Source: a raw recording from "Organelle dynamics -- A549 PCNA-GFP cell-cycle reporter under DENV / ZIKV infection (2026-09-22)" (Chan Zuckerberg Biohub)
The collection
Live A549 human lung adenocarcinoma cells, endogenously tagged with PCNA-GFP, were left uninfected (well C2) or infected at MOI 5 with Dengue (C3) or Zika virus (C4), 70,000 cells seeded per well. Each condition was filmed in 28 fields, to follow the cell-cycle reporter and cell appearance during infection.

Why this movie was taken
It is one field of the Zika well, not chosen for what it shows, so it may be uneventful. Left panel: PCNA-GFP fluorescence (white), which marks DNA replication foci in S phase; gamma 0.55, and the brightest parts can saturate. It is the archive's projection, which may not span the cells' whole depth. Right panel: label-free phase of the same field, a single plane. No channel reports which cells are infected. There are 91 frames, 30 min apart, from 3 h to 48 h after infection, so virus was added before filming began. Scale 0.227 µm per pixel as stated. Contrast is fixed across movies; bleaching, drift and focus are not corrected. Fields of one well can overlap and are not independent replicates.

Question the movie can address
Do PCNA signal and pattern, cell division, cell shape and cell number change over this period in the Zika-exposed well, and if so when and in which cells?

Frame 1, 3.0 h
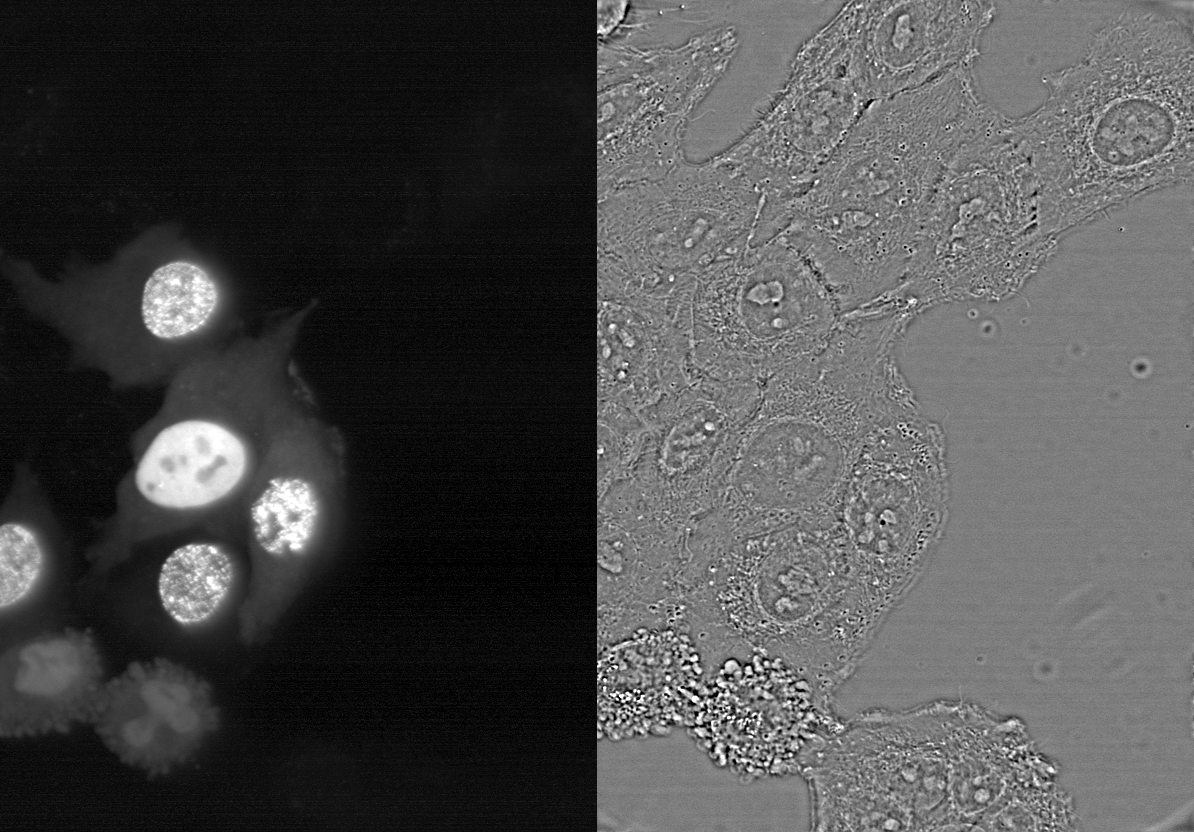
A549 cells grow as a flat epithelial sheet, here with a free edge bordering bare substrate. PCNA is the sliding clamp that encircles DNA and tethers polymerases at replication forks, so PCNA-GFP gathers into foci during S phase and spreads evenly through the nucleus in G1 and G2. Zika, an RNA virus, replicates on remodelled ER membranes in the cytoplasm. At 3 h entry and first translation are probably under way, so the film can ask whether cycling, shape or survival later changes, though nothing marks which cells are infected.

Several cells are already replicating DNA. Three nuclei carry many small foci, suggesting early to mid S, while the one near the free edge has coarser clusters, consistent with mid to late S. The largest nucleus is evenly bright and excludes PCNA from its nucleoli; its size favours G2, but one frame cannot settle that. Many neighbours with intact nuclei in phase show almost no GFP, probably because they lack the tag or express little PCNA.

Two adjacent cells are rounded and covered in blebs, with dim PCNA spread beyond the nucleus. They may be dying, or daughters blebbing after division; so early, this cannot be pinned on virus.

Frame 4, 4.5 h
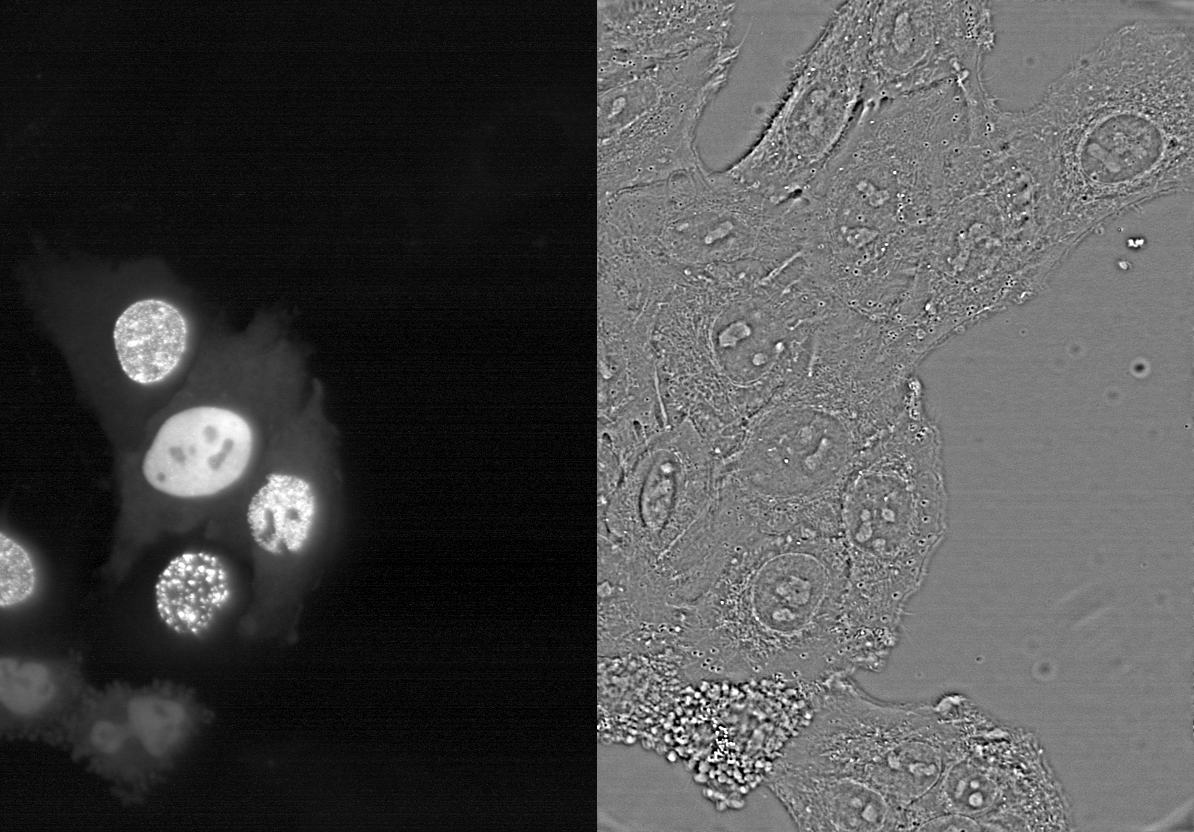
S phase is moving forward on the normal replication timetable in at least two cells, so nothing yet suggests that Zika exposure has stalled replication forks. In the lowest of the replicating nuclei, PCNA goes from dense small foci to fewer, larger, well-separated ones over a darkening nucleoplasm. This fits a move into late S, when clustered forks copy heterochromatin while much of the euchromatin is finished. The uppermost nucleus gains a fine PCNA rim along its envelope, as expected in mid S, when peripheral chromatin replicates.

The free-edge nucleus now looks earlier than I called it: its foci have become finer and fill the nucleoplasm except the nucleoli, which suggests early S. The largest nucleus stays evenly labelled, still compatible with G2, and has not entered mitosis.

The two blebbing cells have not respread after 1.5 h. Post-mitotic blebbing usually settles sooner, so death is now likelier, though its cause remains unknown.

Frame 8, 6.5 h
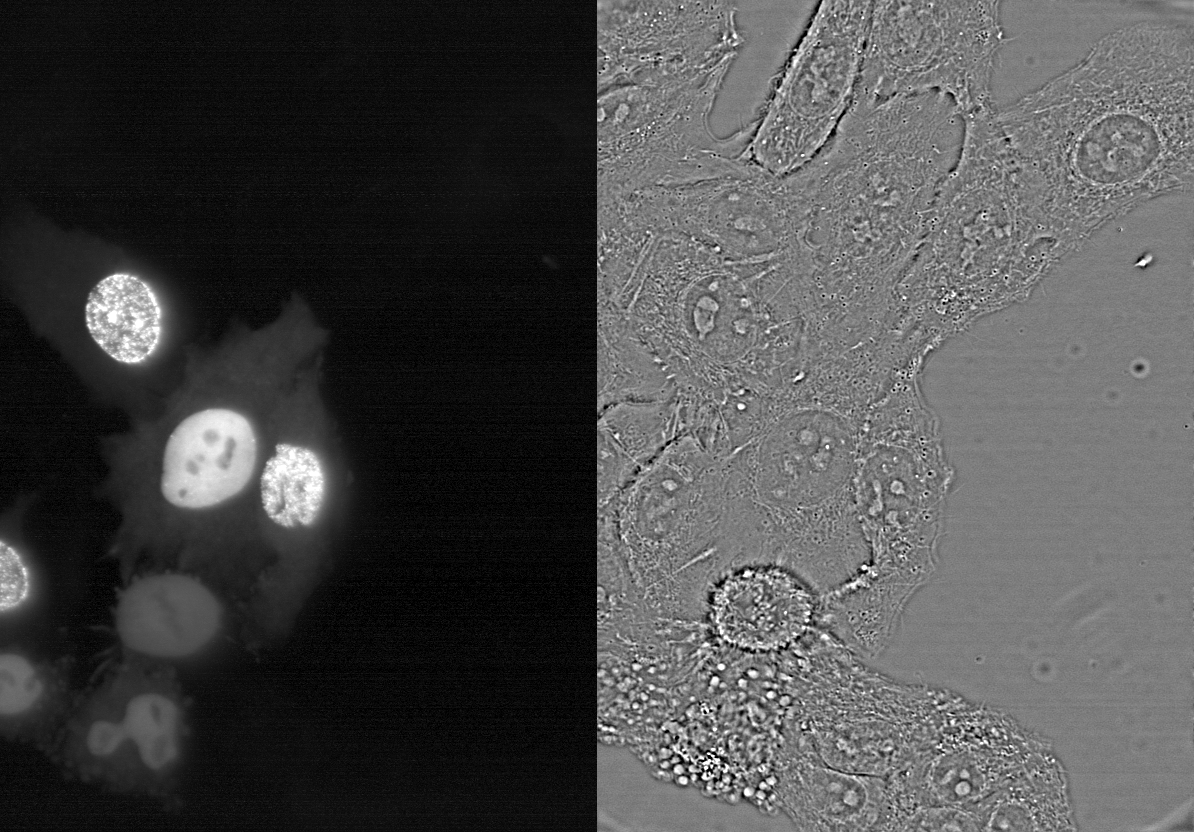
The lowest nucleus has finished S phase and entered mitosis, so this cell can pass the G2/M boundary in the Zika-exposed well, whether or not it is itself infected. Its large late-S foci are almost gone by 5.0 h, leaving a few small spots as PCNA is unloaded from finished forks and spreads through the nucleoplasm. By 6.5 h the cell has rounded up on retraction fibres and PCNA fills it evenly at lower intensity, as expected once the nuclear envelope breaks down. A faint dark band across it is probably the aligned chromosomes, which exclude PCNA. G2 lasted only about 1 to 1.5 h.

The uppermost nucleus and the one at the field edge sharpen their peripheral PCNA rims, suggesting progress through mid S. The largest nucleus has stayed uniform throughout, so it is in a longer G2, or perhaps G1.

My lean toward death in the blebbing pair now looks less secure: their blebs are sparser and PCNA stands out more clearly in their nuclei, one of them lobed.

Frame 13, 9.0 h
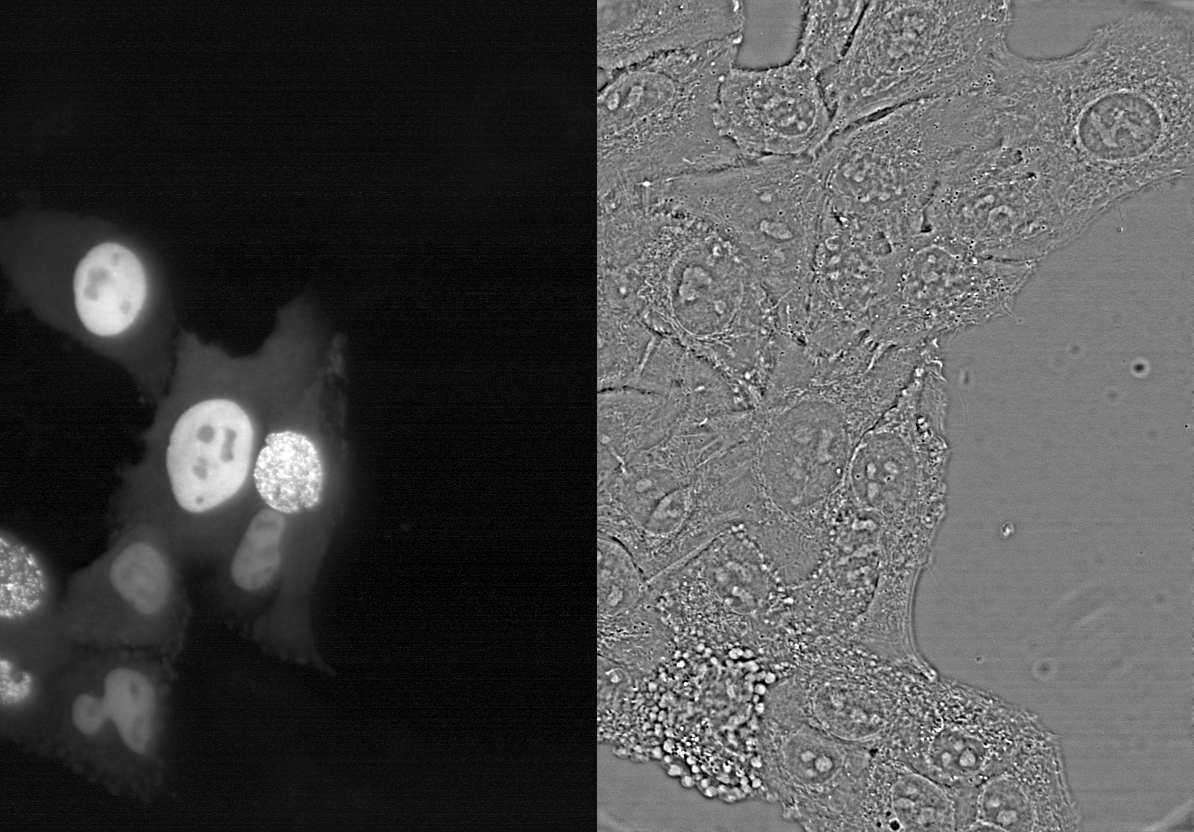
Division is finishing here in several cells, so mitotic exit and S-phase completion both continue in this Zika-exposed well. The mitotic cell splits by 7.0 h, and its daughters bleb as the cortex contracts, then flatten. PCNA re-enters their nuclei by 7.5 h and stays dim and even, as expected in G1. Cells with almost no GFP divide too: two are constricted at 7.5 h, and a third narrow cell beside them probably divides, since more nuclei occupy that area by 9.0 h.

The uppermost nucleus completes S phase: PCNA coarsens, leaves scattered late-S foci at 8.0 h, and is uniform by 8.5 to 9.0 h as the clamps unload. Its brightness now matches the largest nucleus, strengthening G2 for that cell, though it has waited over 6 h. The free-edge nucleus is still replicating.

I was wrong to lean toward death for both blebbing cells: the one at the field edge now shows replication foci, so it has probably entered S phase. Its lobed neighbour still blebs, with uniform nuclear PCNA.

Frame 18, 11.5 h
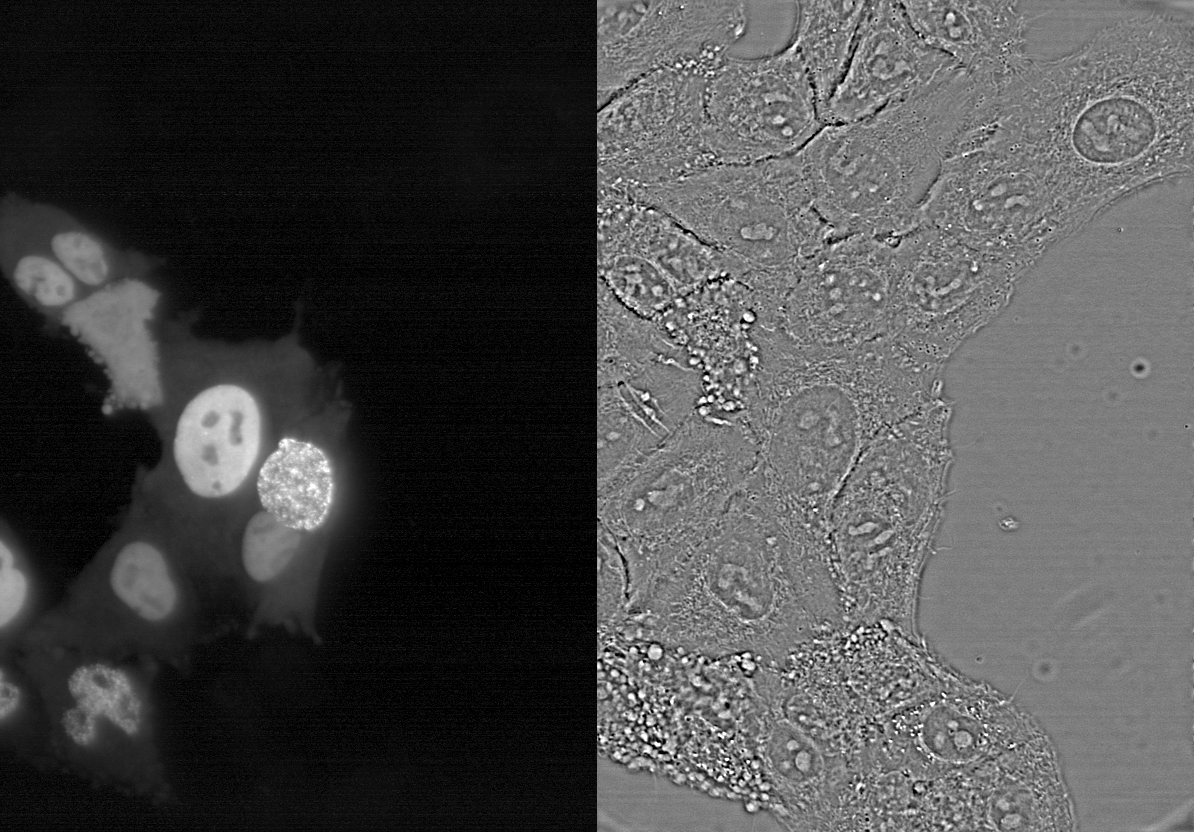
One PCNA-labelled cell gets through mitosis but partitions its nuclei wrongly. In the uppermost cell, PCNA becomes mottled at 9.5 h, consistent with condensing chromatin excluding it, then evenly fills the rounded cell at 10.0 h. By 10.5 h two nuclei are refilling with PCNA side by side in one compartment, while the adjoining compartment keeps diffuse PCNA, blebs and shows no nucleus through 11.5 h. The furrow probably cut beside the segregated chromosomes, leaving a binucleate cell and an anucleate cytoplast; misplaced spindle or midzone signals could do this. The same miscarriage happens twice in one uninfected field of this experiment, so these cells can make this error without Zika. Low-GFP cells divide normally elsewhere at 10.0 to 10.5 h.

The replicating nucleus at the field edge loses its coarse late-S foci between 10.0 and 10.5 h, finishing S phase. The lobed nucleus gains foci at 10.5 h, so this blebbing cell has probably entered S too. The free-edge nucleus still replicates, and the largest remains uniform, making a prolonged G2 or arrest more plausible.

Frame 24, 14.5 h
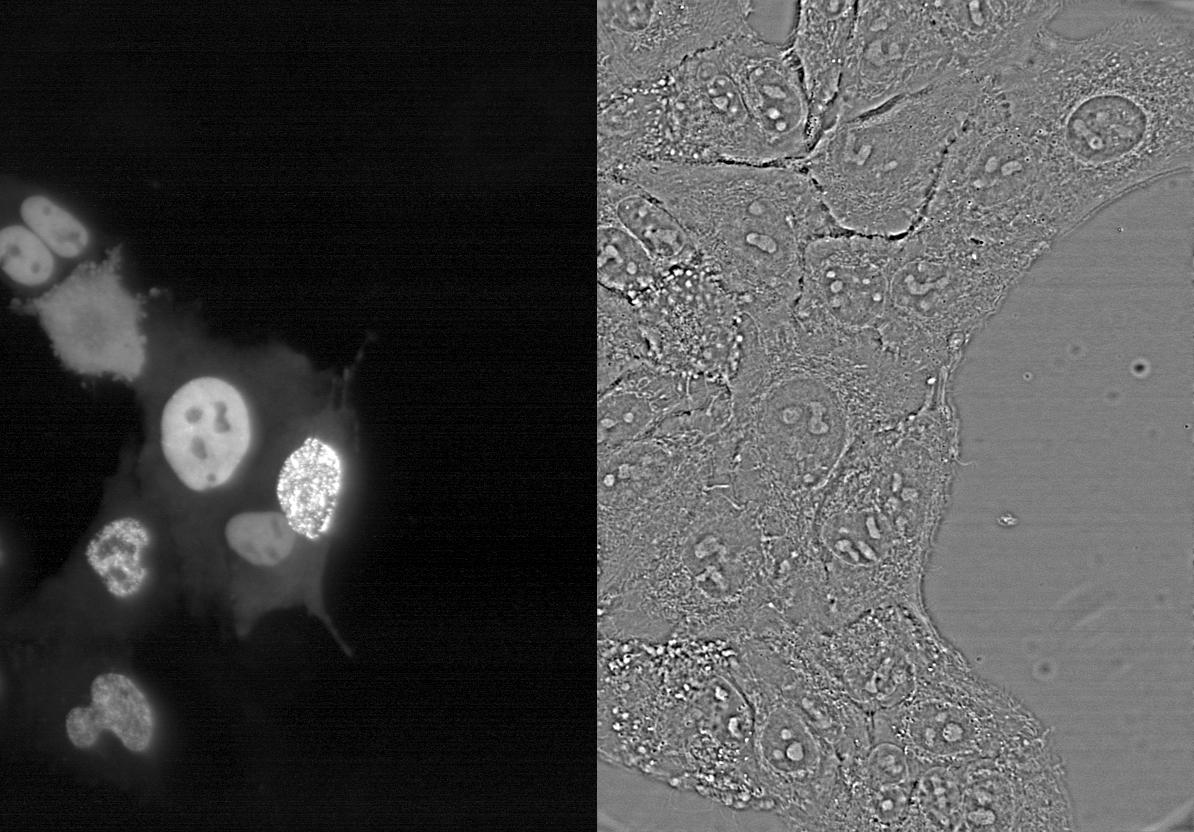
One probable daughter of the 6.5 h mitosis has re-entered S phase, so G1-to-S commitment continues in this Zika-exposed well. Its PCNA is even at 12.0 h, speckled at 12.5 h, and gathered into dense clusters around PCNA-poor nucleoli by 14.5 h, as clamps load at origins that have fired. That gives a G1 of about 5 h, yet the probable sister remains dim and uniform. Sisters commonly differ in inherited CDK activity or p21, so unequal infection need not be invoked.

The free-edge nucleus brightens and strengthens its peripheral PCNA, suggesting slow progress into mid S. After over 11 h of foci, its replication looks prolonged, possibly from replication stress. The largest nucleus is unchanged.

The nucleus-free cytoplast retracts into a compact, blebbing body, still holding PCNA; its contractile cortex evidently needs no nucleus in the short term. Beneath the lobed nucleus, blebbing subsides as its foci become finer, so that cell is probably recovering. A low-GFP cell rounds at 12.0 h, then respreads, consistent with another division.

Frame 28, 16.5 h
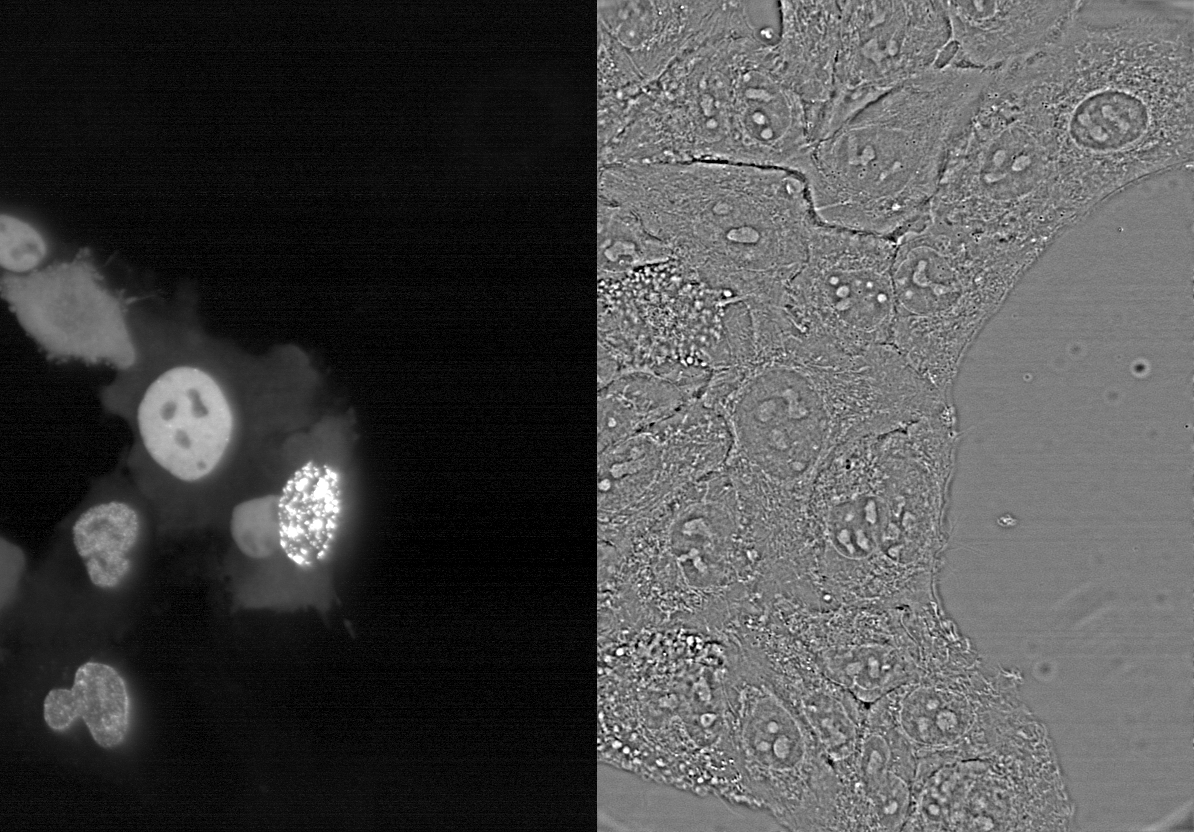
Replication in the free-edge nucleus is slow but not blocked. Its PCNA gathers from fine foci with a bright periphery into fewer, larger clusters by 16.0 to 16.5 h, as expected when forks move into late-replicating heterochromatin. Foci have persisted for over 13 h, so mild replication stress remains possible, but the order of S phase is intact.

The daughter that entered S near 12.5 h now has finer foci spread through its nucleoplasm, consistent with early S, while its probable sister stays dim and even. The lobed nucleus gains a PCNA rim, suggesting mid S. The largest nucleus is still mostly uniform, but a few tiny spots appear from about 15.5 h; if they become foci, it is entering S and my G2 reading was wrong.

The nucleus-free cytoplast elongates and blebs less, retaining PCNA and tightly packed cytoplasmic granules, so its membrane is probably intact. No cell clearly divides or dies, and no Zika effect is evident.

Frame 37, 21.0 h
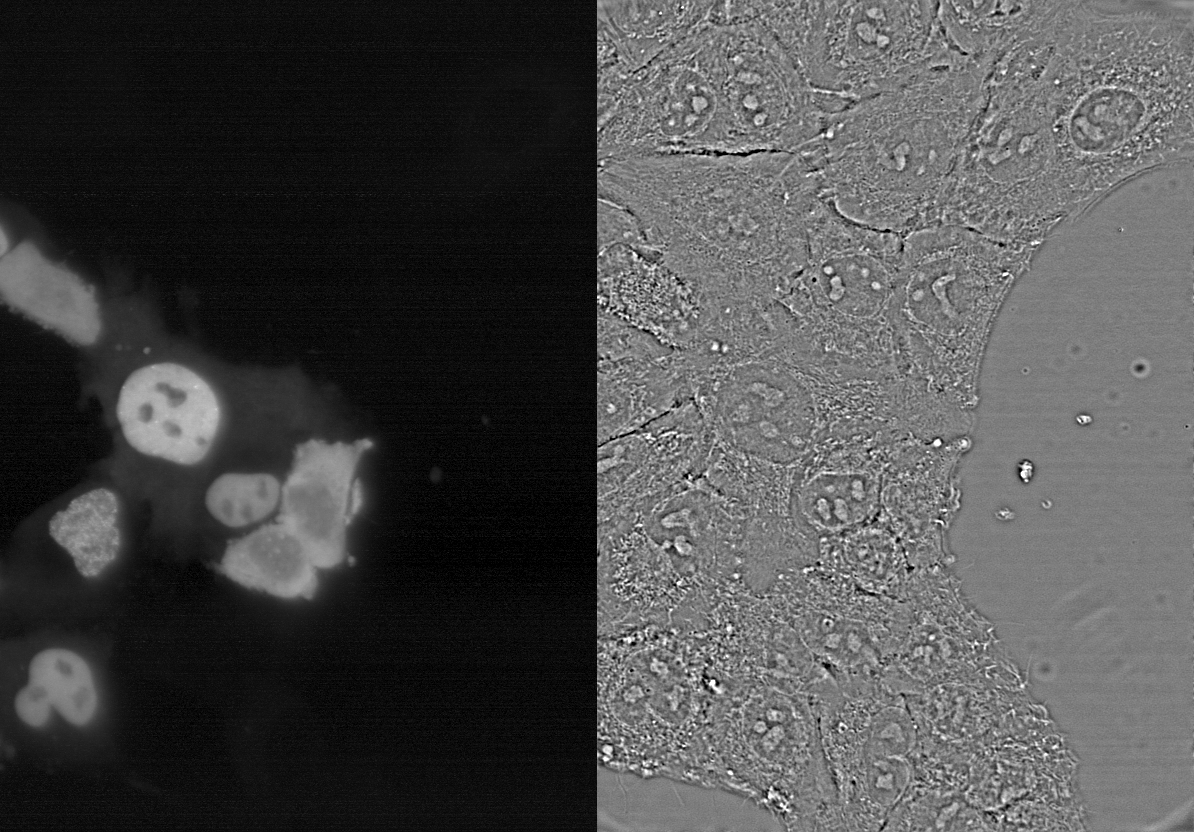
The free-edge cell completes its slow S phase and divides, so any replication stress did not stop it. Its large late-S foci persist at 17.0 h but are gone by 18.0 h as clamps unload. After roughly 1.5 to 2 h of G2, PCNA floods the cell at 19.5 h as the nuclear envelope breaks down, and two blebbing daughters stand apart by 20.0 h. At 21.0 h they have flattened, but PCNA remains cytoplasmic around dimmer, nucleus-sized centres, whereas the earlier daughters refilled their nuclei within about 0.5 h. Nuclear import or envelope resealing is probably impaired or delayed. Virus is not needed to explain it: a brightly labelled pair in an uninfected field also went at least 3 h after division without concentrating PCNA in its nuclei. The earlier cytoplast shows no nucleolus or nuclear outline in phase through 21.0 h, so it probably does lack a nucleus.

The lobed nucleus runs from coarse foci to uniform PCNA by 20.0 h, finishing S after about 9.5 h, and its cell flattens, supporting recovery. The re-entered daughter still replicates. The largest nucleus stays uniform, its tiny spots never becoming foci. Low-GFP cells round up and apparently divide around 19 to 19.5 h.

